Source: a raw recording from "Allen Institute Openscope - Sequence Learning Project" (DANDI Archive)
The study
Head-fixed mice on a running wheel passively watch three 2 s greyscale natural movie clips (A, B, C) while a multi-plane two-photon microscope images four visual cortical areas at two depths each. Random-order sessions come before and after training sessions with the fixed sequence A-B-C.

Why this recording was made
It is one of many, not chosen for what it shows, and may be uneventful. It is an excerpt 48 min into a training session (repeats 481-491 of 500; 2 earlier training sessions on record). Awake female mouse 688425, 148 days, Cux2-CreERT2;Camk2a-tTA;Ai93(TITL-GCaMP6f); anteromedial visual cortex (AM), 275 µm deep. GCaMP6f in upper-layer excitatory neurons brightens when a cell fires. Left: fluorescence, fixed contrast. Right: same field as dF/F against each pixel's median in this clip, 0% black to +63% white, so steady brightness is not shown. Flickering speckle is noise. 142 frames over 59.32 s (about 0.42 s each, 4 raw frames averaged); 1.21 µm pixels; single plane, motion-corrected, smoothed. The authors' cell segmentation failed here. Clips follow back to back: C at 0.8 s, A 2.8, B 4.8, and so on about every 2 s to B at 58.9. Running speed, 3 s means: 4-13 cm/s. The view may be rotated or mirrored.

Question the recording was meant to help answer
Do cortical neurons come to predict a learned sequence, and is any such prediction common to several visual areas?

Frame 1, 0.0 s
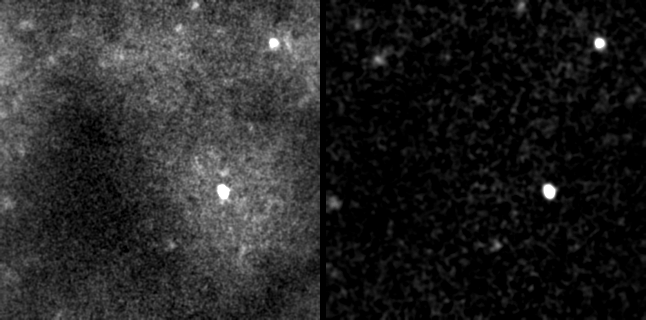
The field holds upper-layer excitatory neurons of a higher visual area, AM, in an awake, running mouse. Cux2-driven GCaMP6f reports their firing: spikes open voltage-gated calcium channels, calcium enters the soma and binds the sensor, and fluorescence rises within tens to hundreds of milliseconds, then decays over roughly a second or less after a short burst. These cells combine input from V1, thalamus and other cortical areas with local recurrent excitation, inhibition and running-related modulation. After hundreds of A-B-C repeats, the experiment asks whether they anticipate the next clip rather than merely respond to the present one.

Here, late in clip B, activity is sparse. Two compact, soma-sized sources, one near the field's centre and one in an upper corner, stand far above their own medians, so both cells have probably just fired bursts. A few others, including one toward the opposite upper side and one at the lateral edge, are only weakly raised, perhaps from few spikes or decaying calcium. The rest show just noise, though silence cannot be told from steady firing in dF/F. The broad dim band is probably the shadow of an overlying vessel, where active cells would be harder to detect. One frame cannot link either bright cell to B, to expectation of C, or to running.

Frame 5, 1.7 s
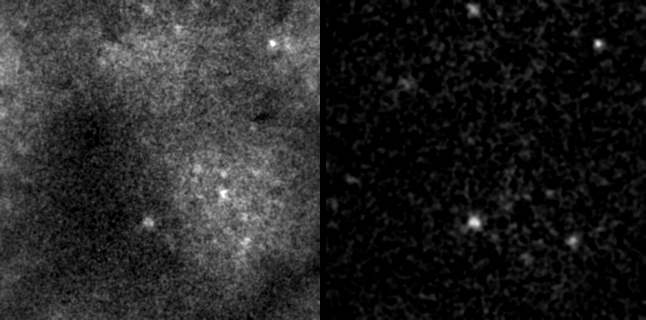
Firing passes from one small set of AM neurons to another as B gives way to C at 0.8 s. The central cell stays at the display's upper limit through 0.8 s, then dims steadily to near its median by 1.7 s, as expected when spiking stops and calcium is pumped out and unbinds from GCaMP6f. Its last spikes therefore probably fell near the clip change. It remains visible in raw fluorescence, so its resting signal is high.

The upper-corner cell fades sooner, is down to a partial signal at 0.8 s and near baseline by 1.3 s, then rises again at 1.7 s, implying a second, weaker burst. The lateral-edge cell was at the start of a rise, not decaying: it peaks at 0.4 s, late in B, and fades through early C. About 0.9 s into C, a neuron beside the dim band newly brightens, with weaker rises in two others. These could be responses to C's content, but one pass cannot separate that from spontaneous or running-related firing.

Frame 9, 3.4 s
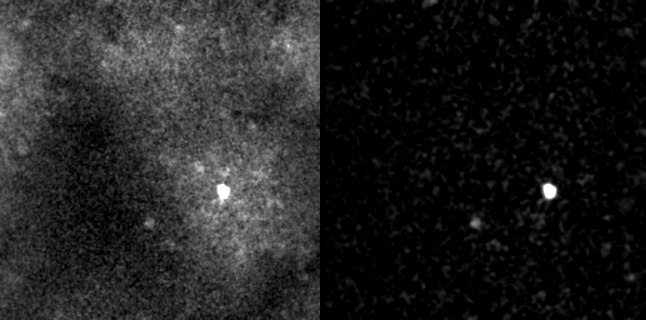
AM's firing stays confined to a few neurons and passes from the cell beside the dim band to the central cell as C gives way to A at 2.8 s. The cell beside the dim band keeps firing after 1.7 s, since its GCaMP6f signal exceeds the display limit at 2.1 and 2.5 s, then falls to a faint residue by 3.4 s. Its spiking therefore probably ended late in C, and what lingers into A is mostly calcium being cleared.

The upper-corner cell and the other weakly active cells return to near baseline by 2.5 s. The central cell is only slightly raised at 2.9 s but saturates at 3.4 s, a jump that suggests a strong burst about 0.1–0.6 s into A. That would suit a visual response to A's opening, but this cell was also active late in B, so it is not tied to one clip. Recurrent input or running could also have driven it, and nothing here shows clear firing ahead of A.

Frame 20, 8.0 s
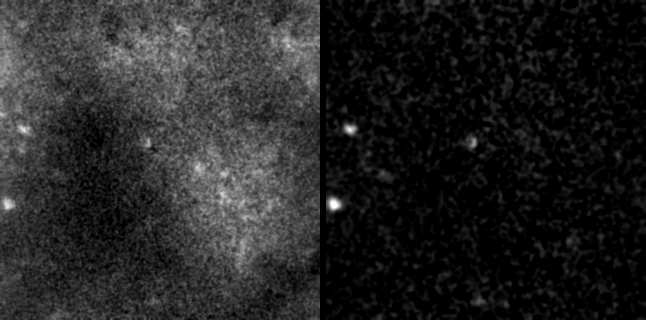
AM's firing again passes through a few neurons at a time, and the first repeat of B and C brings back only some of the same cells. The central cell's GCaMP6f signal stays beyond the display limit from 3.4 to 4.6 s, is moderate at 5.0 s and reaches baseline by 5.9 s. That is too long for a single brief burst, so spiking probably continued through A. About 1.2 s into B, when it was strongly active a cycle earlier, it shows only a faint rise at 6.3 s, and the upper-corner cell is hardly raised.

Other neurons fire late in B instead. One beside the dim band bursts from 6.3 s, stays bright into early C and fades by 8.0 s. An immediate neighbour of the upper-corner cell is strongly bright at 6.7–7.2 s. Two neurons near one lateral edge then burst from 7.6 s, in C. One is the edge cell that fired around the previous B-to-C switch, though now clearly after it. The cell beside the dim band that fired strongly at this point of the previous C is silent, which weakens the idea of a reliable response to C. Trial-to-trial variability, common in visual cortex, or changes in running could explain the turnover.

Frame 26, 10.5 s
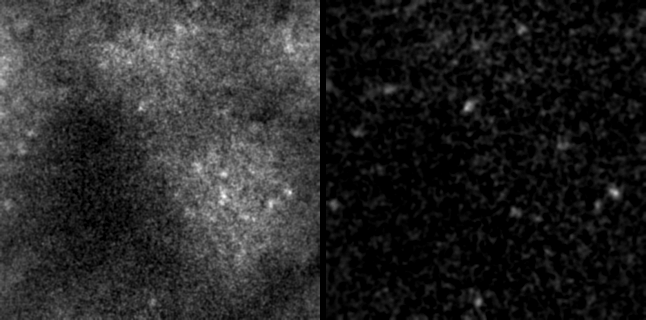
AM's active set turns over again as C gives way to A at 8.8 s, and the central cell fires early in A for a second time. It jumps from baseline to a moderate level at 9.3 s, 0.5 s into A, close to where it saturated in the previous A at 3.4 s. A response to A's opening is the simplest reading, weaker on this pass; running or recurrent input could also contribute.

The two lateral-edge neurons hold their GCaMP6f signal across the switch until about 9.3 s, then fade by 10.5 s. That is too long for one short burst, so they probably kept spiking into early A. A weakly raised cell near the lower edge stays so throughout, consistent with sparse, continuing spikes.

One neuron toward the upper lateral side begins to rise faintly at 8.4 s, peaks at 8.8 s and is nearly gone by 9.7 s. Its firing probably began before A could drive it, as anticipation would require, but a response to late C or spontaneous firing fits one pass equally well. A cell cut by the field edge rises from 9.7 s, peaks at 10.1 s and is nearly gone by 10.5 s, a fast fall. By then, late in A, neurons beside the dim band and at the opposite lateral side are newly active.

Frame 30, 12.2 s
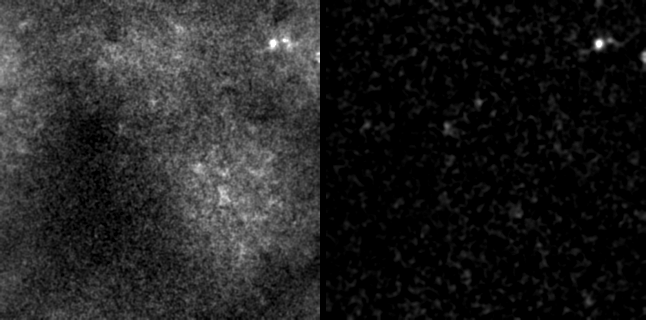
AM's active set changes again as A gives way to B at 10.8 s, with different neurons firing at different times within B rather than in one burst at its onset. The brightest lateral-side cell and the cell near the lower edge lose their GCaMP6f signal by 10.9 s, so their spiking probably ended late in A. Beside the dim band, activity passes from one neuron to an immediate neighbour about 13 µm away by 10.9 s. The field is steady, so these are two cells; the second declines slowly through 12.2 s.

A neuron within the lower dim band is raised at 10.9–11.4 s, and one in a lower corner peaks at 11.4 s and is gone by 12.2 s. Between 11.8 and 12.2 s, 1.0–1.4 s into B, the upper-corner neuron fires a strong burst, in the same place as late in B at the start, while its near neighbour rises weakly. This hints at a response to late B or expectation of C, but in the B between, the corner cell was hardly raised and only the neighbour fired, so chance or running remains plausible.

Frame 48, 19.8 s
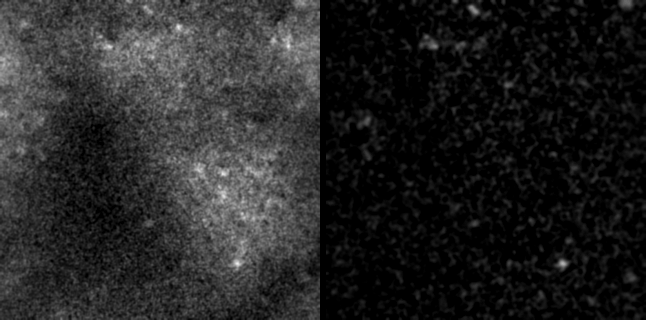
AM's firing now repeats at more than one place in the sequence. In mid-C, the neuron beside the dim band that fired in the first C bursts again at 13.9–14.7 s, peaking 1.5 s into the clip, together with the lateral-edge cell that fired in both earlier C passes. Late in B, the upper-corner neuron is strongly bright at 18.5 s, in the same place as at 0.0 and 12.2 s, so three of four B passes fit. The central cell joins it at 18.5 s, as at 0.0 s, and both are near baseline at 19.8 s, in C. Shared drive from clip content is the simplest explanation. Expectation of the next clip would look alike in a fixed order, and running remains possible.

Between these bursts, other neurons take turns: one near the upper margin rises from 14.3 s, before A, and stays raised to 16.0 s, when another cell to the central cell's lateral side is bright, 1.1 s into A. The central cell is silent early in this A. Early in B, at 17.2 s, the bright cell beside the lower dim band is one that also fired early in the second B. At 19.8 s only weaker activity remains.

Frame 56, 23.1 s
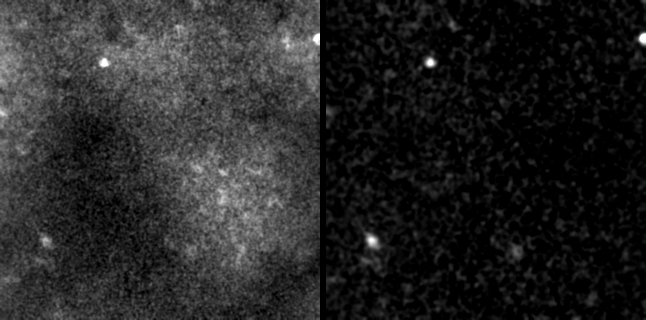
AM goes from sparse firing through A to near-synchronous bursts in three widely separated neurons just after B begins at 22.8 s. At 23.1 s one cell above the dim band and one at the upper lateral edge exceed the display limit, while a third, low on the opposite side, is strongly bright. The first two were at baseline at 22.7 s. This fits a common visual drive from B's opening relayed to AM, with a fast GCaMP6f rise. The low cell shows a barely raised glow at 22.7 s, too near noise and the clip change to count as anticipation. Earlier B onsets showed no such group, so running or a spontaneous network event is possible.

Before this, the lower cell active in C fades by 21.0 s. The central cell rises modestly at 21.5 s, 0.6 s into A, as it did more strongly at 3.4 and 9.3 s, so early A drives it on three of four passes. The neuron lateral to it then fires at 21.9–22.3 s, 1.0–1.4 s into A, much as at 16.0 s. Each cell thus keeps its own place within A.

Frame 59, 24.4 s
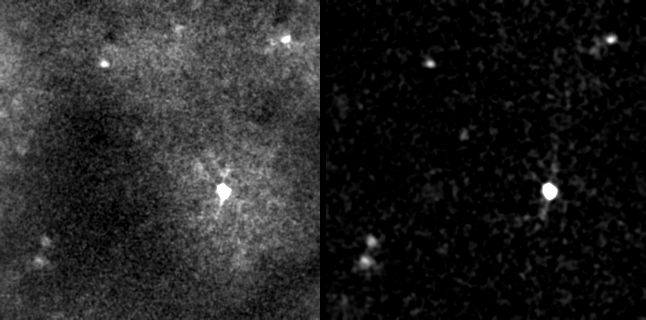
AM's firing at B's opening spreads into a staggered sequence, so one brief shared volley does not explain it. The upper-edge cell is still at the display limit at 23.6 s, then drops sharply by 24.0 s and is almost gone. The cell above the dim band grows and stays strong through 24.0 s, so it probably kept spiking. A neuron beside the low cell joins by 23.6 s, and both begin to fade by 24.4 s. Weaker rises in and beside the dim band are brief.

Late in B, the upper-corner neuron is only faintly raised; its immediate neighbour, active late in the second B, begins rising at 24.0 s and is brighter at 24.4 s. The corner cell has therefore burst clearly in three of five B passes, with its neighbour taking over in the other two. The central cell jumps from a faint rise to beyond the display limit in one frame, a strong burst. Its proximal processes brighten too, probably because backpropagating spikes admit calcium into dendrites. Its late-B firing repeats that at 0.0 and 18.5 s, strengthening the case for late-B drive, but expectation of C remains indistinguishable.

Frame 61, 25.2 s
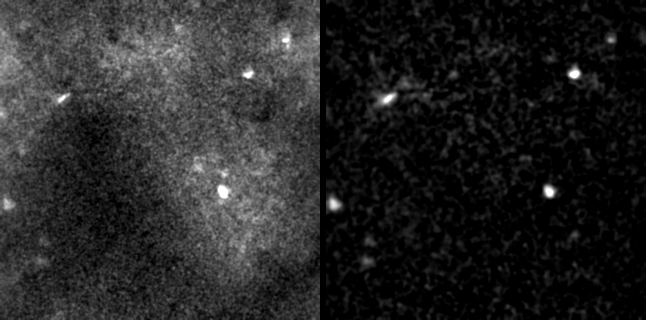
AM's firing changes hands within one frame as B gives way to C at 24.8 s. By 25.2 s, three widely separated neurons have jumped from near baseline: one on the upper lateral side, one at the opposite lateral edge, and an elongated source above the dim band. The elongated one may be a soma or process cut obliquely by the plane. A visual drive from C's abrupt onset would explain such a near-synchronous rise, much as three other cells burst just after B began at 22.8 s. None rises clearly before C, so this group offers no sign of anticipation. The lateral-edge cell also fired around 0.4–0.8 s and in C at 8.0 and 14.3 s, which favours a C-related drive; the other two had no noted earlier burst, so running or spontaneous network activity remains possible for them.

The central cell stays at the display limit through 25.2 s, while its processes had already lost their glow by 24.8 s, probably because thin dendrites clear calcium faster than the soma. The near neighbour of the upper-corner cell fades, and the cell above the dim band is nearly gone by 24.8 s.

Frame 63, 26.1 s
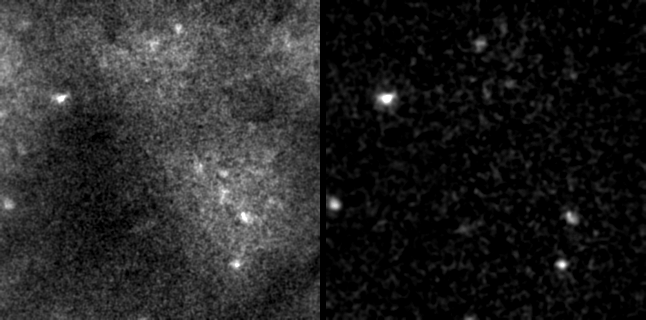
AM's rise at C's opening breaks up into responses of different lengths, as happened after B began at 22.8 s, so any shared onset drive does not hold the cells together. The upper lateral-side neuron dims by 25.7 s and is gone by 26.1 s, as a short burst would do. The lateral-edge neuron stays bright and only begins to fade by 26.1 s. The elongated source strengthens and remains saturated 1.3 s into C, so it probably keeps spiking. Its outline becomes more compact while neighbouring cells stay in place, perhaps because an adjoining process clears or an immediate neighbour joins in.

The late-B cells finish: the central cell falls from saturation to about half at 25.7 s and to baseline by 26.1 s, implying its spiking ended around 25.2 s, and the upper-corner cell's neighbour returns to baseline too. By 26.1 s two neurons below the central cell newly fire, with weaker rises near the upper and lower margins. They come too late for a common response to C's onset; mid-C content or recurrent input could drive them.

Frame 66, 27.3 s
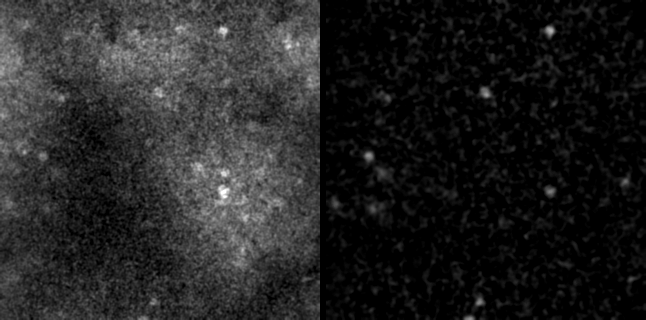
AM's firing at the C-to-A switch (26.8 s) passes to two upper neurons that begin before A appears. One near the upper margin and one between it and the field's centre rise together at 26.5 s, 1.7 s into C. Both exceed the display limit at 26.9 s and are fading by 27.3 s, as after short bursts. This early start is what anticipation of A would require, but shared drive from late C would look the same, and running could contribute. The upper-margin cell is in the same place as the one that began firing late in C at 14.3–14.7 s, which favours sequence-locked firing over chance.

The elongated source dims sharply at 26.5 s and is almost gone by 26.9 s, so its spiking stopped before C ended. The lateral-edge cell fades more slowly, while the two cells below centre had only brief bursts.

At 27.3 s, 0.4 s into A, the central cell rises moderately, as at 3.4, 9.3 and 21.5 s. Four of five A passes now show it, so a response to A's opening with variable strength looks likely; the same cell's late-B bursts show that it is not tuned to A alone. Cells in and beside the dim band rise faintly too.

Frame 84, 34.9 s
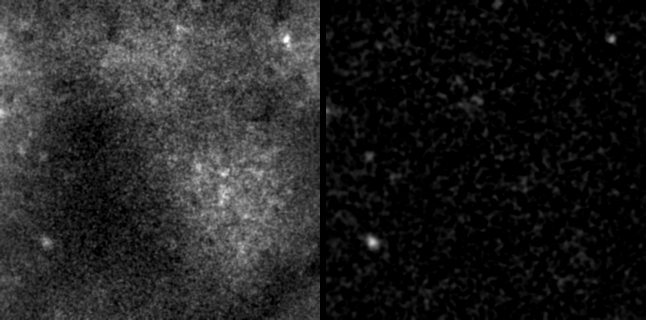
AM settles into sparse firing that mostly repeats earlier places in the sequence. Late in A, at 28.6 s, three separated neurons are bright, among them the cell lateral to the centre that also fired late in A at 16.0 and 22.3 s. All are near baseline by 29.9 s, 1.1 s into B, when the upper-corner neuron is strongly active; it exceeds the display limit at 30.3–30.7 s and is weaker at 31.1 s, just into C. That makes four clear bursts in six B passes. The central cell stays silent, so the late-B pairing is not obligatory.

Through late C activity is weak, and the two upper neurons that preceded A last cycle are not raised by 32.4 s, which weakens the anticipation reading. The central cell then bursts strongly at 33.2 s, 0.4 s into A, its fifth early-A response in six passes, and the cell lateral to it follows at 34.1 s, 1.3 s into A. This fixed order within A points to drive by the clip's unfolding content.

At 34.9 s, as B opens, a low neuron beside the dim band is strongly bright and the upper-corner cell's neighbour moderately so. Both had already risen by 34.5 s, late in A, and the neighbour is now fading, so late-A drive, anticipation or spontaneous firing could explain them, but B's onset cannot.

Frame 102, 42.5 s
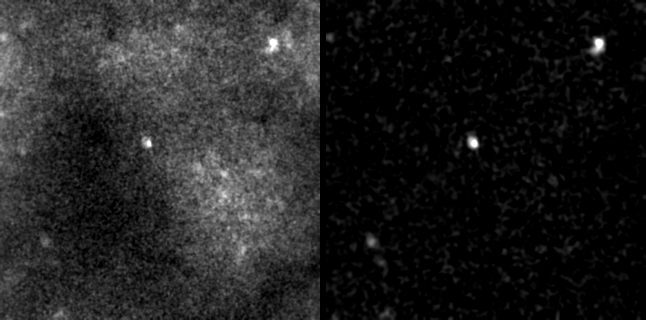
AM's upper-corner neuron bursts again late in B: it rises at 41.7 s and exceeds the display limit at 42.1–42.5 s, 1.2–1.6 s into the clip. A cell beside the dim band joins at 42.5 s, the same one that fired hard late in B at 6.3–6.7 s; the central cell stays at baseline. In the B pass before, the corner neuron was only faintly raised at 36.2–36.6 s. Late-B drive with a variable gain fits best; expectation of C remains indistinguishable here, since the order never changes.

A third cell, about 10 µm beyond the corner cell's near neighbour, behaves differently. It stays saturated or nearly so through C (37.4–39.1 s), dips in A at 40.0 s and fires hard again from 40.4 s into early B, so its firing is not tied to one clip.

The lateral-edge cell fires again in C, at 37.9 s, and a low neuron joins at 38.3–38.7 s. In A, the central cell is barely raised, but the neuron lateral to it fires at 40.0–40.4 s, its fifth late-A burst in a row. Another edge neuron stays bright into B, so it probably kept spiking or fired again across the switch. The low neuron beside the dim band, strong early in the previous B, is moderately active again at 42.1 s.

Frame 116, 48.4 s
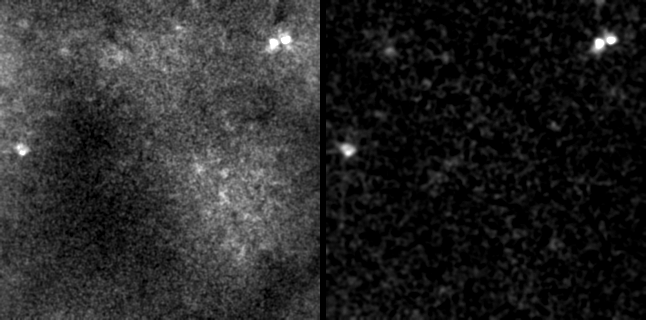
AM again reaches strong firing late in B: at 48.4 s, 1.5 s into the clip, the upper-corner neuron bursts beyond the display limit. That makes six clear bursts in nine B passes, with faint rises in the other three, so its late-B timing looks reliable and its gain variable, as reported for movie responses in V1 across weeks (PMC8397750). Its close neighbour is saturated at the same time, which confirms they are separate cells, and a lateral-edge neuron is strongly bright.

The cell beside the dim band that shared the last late-B burst parts company with it. It keeps a strong residue at 43.3 s and clears by 44.2 s, then fires hard at 45.9–46.7 s, 1.0–1.8 s into A, and is near baseline by late B. Its link to late B therefore weakens; recurrent drive or running could recruit it.

Between these bursts, AM is nearly quiet late in C (44.6 s), offering no clear sign of anticipating A. The central cell then rises at 45.0–45.4 s, 0.1–0.5 s into A, further supporting an early-A response. At 47.1 s, as B opens, another neuron beside the dim band fires, as it did at the B openings at 10.9, 17.2 and 35.3 s. Expectation of C still cannot be separated from late-B drive within this fixed order.

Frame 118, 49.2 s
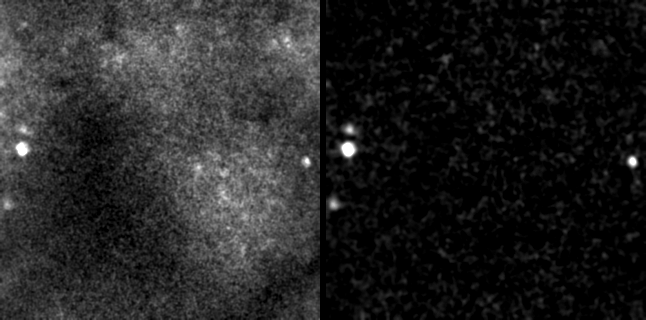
AM hands its firing from the late-B upper-corner neuron and its neighbour to cells near both lateral edges, and part of this handover starts before C can have driven it. Both upper-corner cells drop from saturation to partial signal at 48.8 s and are almost at baseline by 49.2 s, so their bursts probably ended before C began at 48.8 s.

The lateral-edge neuron already active at 48.4 s instead strengthens beyond the display limit and stays there, implying continued spiking across the switch. Two neighbours along that edge join in the frame at the switch, as does a cell on the upper lateral side that is gone a frame later. One of these neighbours is the edge cell that fired in C at 8.0, 14.3, 25.2 and 37.9 s, so its return fits a recurring drive around C's opening. With other faint rises around the field equally short-lived, a brief network event or a running effect may contribute. Late-B drive and expectation of C fit equally well.

The opposite lateral-edge neuron is only weakly raised at 48.8 s and saturates 0.4 s into C, which better suits an onset response, but it had no noted burst at earlier C openings.

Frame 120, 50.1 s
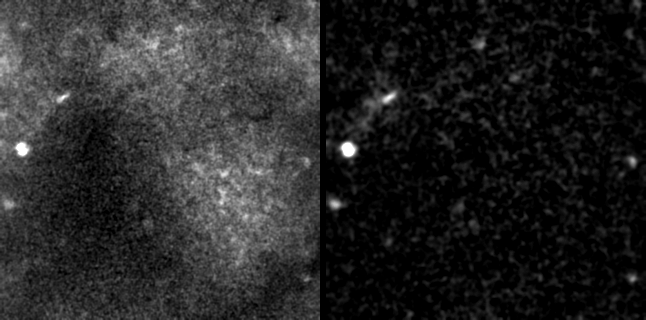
AM's activity in C centres on one persistently firing lateral-edge neuron while its partners fall away and new sources join at staggered times. That neuron has stayed beyond the display limit from before C began to 1.3 s into it. This is longer than GCaMP6f usually takes to decay after a short burst, so it is probably still spiking. Its immediate neighbour fades by 50.1 s, whereas the edge cell that recurs in C is strong at 49.6 s and still well raised at 50.1 s. The opposite lateral-edge neuron stays bright to 49.6 s and then drops to a partial signal, as expected when a short response to C's opening ends.

A cell above the dim band flares at 49.6 s and gives way at 50.1 s to a separate, elongated source with a faint diffuse trail. Neighbouring cells have not moved, so tissue shift is unlikely; calcium in an obliquely cut dendrite and nearby neuropil is plausible. It lies in the same place and has the same outline as the elongated source active in C at 25.2–26.1 s, hinting at C-related drive, but it begins later and most C passes lacked it.

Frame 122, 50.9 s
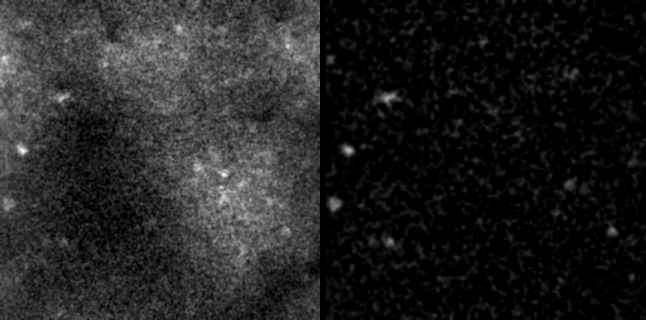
AM's firing winds down before C ends, with no strong group leading into A at 50.8 s. The persistent lateral-edge neuron finally drops below the display limit, shrinking at 50.5 s and only moderately raised by 50.9 s. This steady fall suggests its sustained spiking stopped around 50.1-50.5 s, leaving calcium to be cleared. The elongated source stays bright at 50.5 s, then fades too. Its diffuse trail has already shrunk to a local halo, consistent with thin processes or neuropil clearing calcium faster.

The edge cell that recurs in C dips at 50.5 s and recovers slightly at 50.9 s; the field is steady, so a few new spikes are the likelier cause. Two weak sources, a low one beside the dim band and one low on the opposite side, appear at 50.5 s, before A, and are already fading. Late-C drive or sparse spontaneous firing could explain them as well as anticipation. The two upper neurons that preceded A at 26.5 s show no clear burst; the one near the upper margin is at most barely raised, further weakening that reading.

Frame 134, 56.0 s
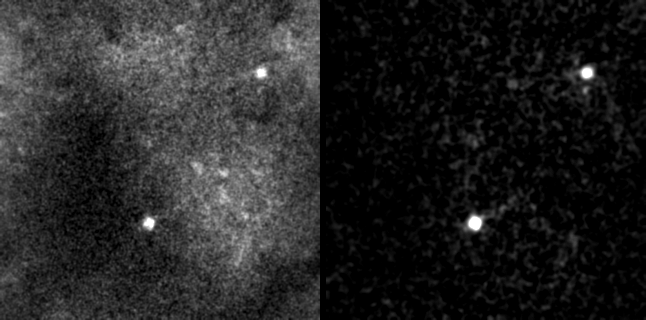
AM drops from scattered, moderate firing to near silence, then produces two strong, widely separated bursts in mid-C. At 55.1 s, 0.3 s into C, almost nothing stands above noise, so this C opening recruited no strong group. By 56.0 s one neuron beside the dim band, already rising at 55.5 s, and one on the opposite upper side exceed the display limit. A faint streak leaves the first cell's soma, perhaps a calcium-filled dendrite. It is the dim-band cell that burst in mid-C at 2.1–2.5 and 14.3 s, so mid-C content probably drives it on some passes; its partner had no noted earlier burst, and recurrent input or running also fits.

Late B brings no strong burst this time: at 54.3 s the upper-corner neuron rises only weakly for one frame, so its response is again present mainly as a matter of gain.

Earlier, the recurring edge cell and the corner cell's neighbour fire early in A (51.3 s), and a low neuron briefly at 51.7 s, while the central cell is hardly raised. A field-edge cell saturates by 52.2 s, before B, and stays bright to 53.9 s; late-A drive or anticipation could contribute. At 53.0 s the B-opening cell beside the dim band fires again.

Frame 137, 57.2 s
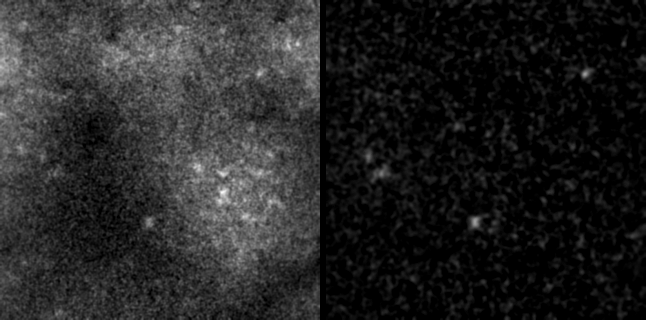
AM falls almost silent as C gives way to A at 56.8 s, because the two neurons that burst in mid-C stop firing and clear their calcium. Both are still at the display limit at 56.4 s but shrinking, then dim together through 56.8 s to about half of it by 57.2 s. This smooth, parallel decline fits GCaMP6f decay after bursts that ended around 56.0-56.4 s, before A could act. The streak beside the dim-band cell is already lost at 56.4 s, consistent with a thin dendrite clearing calcium faster than the soma. Their shared timing suits a common mid-C input, though coincidence or running would look alike.

No strong group precedes A, so this pass adds no evidence of anticipation. At 57.2 s, 0.4 s into A, two weak neighbouring sources appear at the dim band's lateral side, perhaps a few spikes. The central cell looks brighter in raw fluorescence but is barely above its median, so its early-A response is very weak or absent on this pass.

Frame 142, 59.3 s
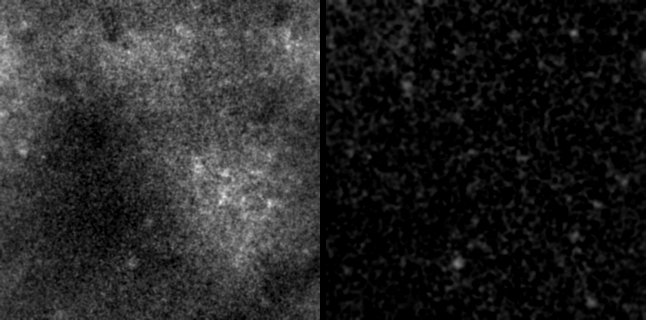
AM stays nearly silent through A and into the opening of B, with only a few weakly active neurons, so the switch at 58.9 s recruits no strong group. The two mid-C cells finish clearing their calcium: the upper one is near baseline by 57.6 s and the dim-band one is barely visible by 58.1 s.

The two neighbours at the dim band's lateral side vary separately. One persists and peaks modestly at 58.5 s, while the other fades by 58.1 s; both are near noise by 59.3 s. A few spikes in each would suffice. A source near the upper corner, at the place of the cell that fired through C and A around 37–41 s, is weakly raised from 58.1 s, too faintly to suggest anticipation of B. A cell lateral to the centre rises only at 58.9 s, too close to the switch to assign to either clip, while a low cell within the dim band is weakly raised from 58.9 s, as it was when B opened at 10.9 s.

The central cell shows no clear rise beyond a trace at 57.2 s, so it answered A's opening in six of ten passes. The excerpt ends before late B, leaving late-B drive and expectation of C unresolved within this fixed order.

